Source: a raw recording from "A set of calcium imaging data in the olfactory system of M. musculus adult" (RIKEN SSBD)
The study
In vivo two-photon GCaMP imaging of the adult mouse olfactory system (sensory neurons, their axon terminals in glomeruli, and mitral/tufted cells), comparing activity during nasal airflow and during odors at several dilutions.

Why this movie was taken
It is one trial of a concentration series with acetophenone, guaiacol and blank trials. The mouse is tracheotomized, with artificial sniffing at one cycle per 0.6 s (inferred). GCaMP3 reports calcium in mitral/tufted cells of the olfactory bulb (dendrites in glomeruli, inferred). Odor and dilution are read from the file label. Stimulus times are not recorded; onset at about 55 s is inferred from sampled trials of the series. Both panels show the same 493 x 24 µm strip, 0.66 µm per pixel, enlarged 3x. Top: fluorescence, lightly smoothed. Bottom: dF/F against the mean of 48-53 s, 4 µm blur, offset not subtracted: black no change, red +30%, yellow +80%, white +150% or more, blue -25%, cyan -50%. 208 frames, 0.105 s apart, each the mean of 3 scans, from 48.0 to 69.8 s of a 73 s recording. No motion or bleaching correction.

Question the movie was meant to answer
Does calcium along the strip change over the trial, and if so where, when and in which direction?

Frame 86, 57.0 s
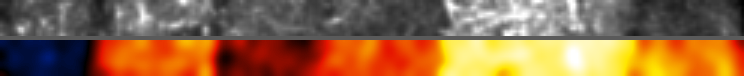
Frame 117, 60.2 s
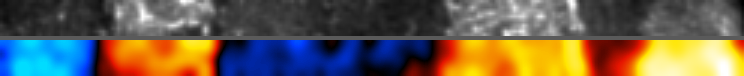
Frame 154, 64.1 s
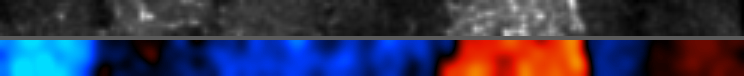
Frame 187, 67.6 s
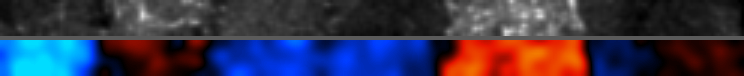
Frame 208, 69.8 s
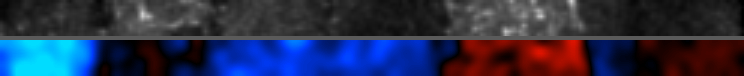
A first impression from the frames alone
After odor, the broad patch pulses about half a pump cycle from its own baseline timing. Seen over the full frame sequence (earlier notes): at 63.3-63.8 s and 66.7-66.9 s the broad patch is low when the far end is high, although both rose together before odor. The far end keeps its timing, so the pump itself did not shift. Inference: the original airflow drive may have adapted, leaving a second, differently timed drive such as odor leaving mucus on the opposite flow phase, or inhibition may now carve the rhythm. A glomerulus' sniff phase would then carry a memory of recent odor.

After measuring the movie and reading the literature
A glomerulus flips its airflow timing after odor
In one trial from one mouse's smell centre, a patch that had pulsed in step with the patch at the far end of the strip pulsed almost half a breath-pump cycle out of step for about seven seconds after a strong odor, while the far patch kept its timing.

What could not be tested comes first: there is no repeat of this odor and dose, no sensory-terminal recording and no pump trace, so this is one event in one mouse and its cause is untested.

Mitral and tufted cell glomeruli here pulse with every 0.6 s pump cycle even without odor. Most patches along the strip peak together; the second patch peaks nearly opposite. So nearly opposite airflow phases already coexist at rest.

The first reader's observation is right. In the acetophenone 1:100 trial, broad patch and far end are within 18 deg in 10 of 10 cycles before odor and 132-173 deg apart in 11 of 11 cycles afterwards. No 2.4 s control window exceeds 31 deg. Far end and second patch keep their timing within about 30 deg, so the pump did not shift. Four other patches largely lost their rhythm and cannot serve as references.

Could the recording have made it? All patches share each frame, so averaging three scans or cutting the excerpt cannot flip one of them; the gray panel avoids the dF/F baseline. Rhythmic vertical motion grew, but to 0.009 um. The pulse scales the whole patch (1.29-fold, unchanged pattern), unlike defocus. A vanished background would have to exceed every patch's resting rhythm. The excerpt ends at 69.8 s, so recovery is not seen; other trials start in phase.

Against a broad claim: the flip is in 0 of 4 other movies, including 0 of 3 odor trials. With guaiacol 1:300 mainly the far end moved. A partial relative is the middle patch after acetophenone 1:2700, shifted 67 deg. Relative to its raised mean, the broad patch's rhythm is no larger than before (0.154 versus 0.141), and quiet patches show a weak late rhythm near the new phase, from scattered light or a shared drive.

Cause: lingering odor should fade, yet mean and amplitude rise over 7 s; it is not excluded. I favour a bulb-circuit re-balance, in which airflow-locked inhibition or an opposite-phase drive dominates a tonically raised level. This is inference; the slow indicator's near-sine waveform cannot separate these.

Nearest paper opened: PMC7378796, where putative mitral cells advance in the sniff during odor. PMC13066794 reports inverted post-odor activity lasting seconds. Neither, as far as read, reports a post-odor inversion of sniff phase. The likely source, Iwata 2017, could not be read, so novelty is provisional. Repeat trials, sensory-terminal imaging and flow reversal would decide.

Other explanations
1) Residual odor arriving on another part of the flow cycle (leaving mucus, reversed flow): about 28%. For: mean stays high; the weak late rhythm of quiet patches also sits near the new phase, which a shared drive could give. Against: over three successive thirds, mean (0.306, 0.323, 0.326) and amplitude (0.040, 0.051, 0.055) rise rather than fade; the new phase is about 130-145 deg from the odor phase. Not excluded. 2) Adaptation or changed airflow response in the sensory neurons themselves: about 15%; the sensory terminals are not imaged in these movies. 3) Optical crosstalk (a vanished common background): under 3%; it would need amplitude 0.078, above the whole resting rhythm of every patch (maximum 0.066). 4) Movement or focus: about 3%. Vertical rhythmic motion does increase but is 0.009 um. The pulse is an overall gain change with an unchanged pattern: peak image = 1.29 x trough image, r 0.986 (before odor 1.25, r 0.978); sharpness changes by 1.7% against 15% for intensity. True depth is not measured. 5) Pump shift or fit error: under 2%. 6) Display, gamma, repeated frames, saturation (0.04%): excluded for a phase flip.

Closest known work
Nearest opened: PMC7378796 (Ackels 2020). Putative mitral cells fire earlier in the sniff during excitatory odor responses (about 60 ms), putative tufted cells do not; attributed to inhibition. Same: odor moves sniff phase. Differs: during odor, not a near half-cycle change after it. PMC13066794 (opened for keyword passages only; iScience 2026): post-odor activity in mouse glomerular M/T dendrites is inverted relative to odor activity and lasts seconds. Same: persistent post-odor change. Differs: passages read concern activity patterns, not timing against airflow. Left as new: near half-cycle, lasting post-odor change of airflow phase in one glomerulus. Not available: Iwata 2017. Abstract only: PMC5179112 (respiration-locked excitation then inhibition of M/T cells), PMC6597857 (inhalation-linked dynamics by cell type), PMC4585128 (habituation reflects reduced peripheral input), PMC3610170.

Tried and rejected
Rejected: pump shift (two reference patches), chance variation (361 overlapping null windows; 0 of 10 versus 11 of 11 cycles), in-plane motion, focus change (peak and trough images share one pattern), mixture of small structures (uniform pixel phase), vanished shared background, saturation and repeated frames. Dropped: the argument that the rhythm became truly larger, because it scales with the raised mean; and strict specificity to one patch, because quiet patches show a weak late rhythm near the new phase. Uninformative: waveform folding. Not possible: trial Mouse1_2. One script failed on syntax and was rerun. A whole-record frequency fit of the second patch in this trial gave 1.617 Hz because its phase moves during odor; it was not used.

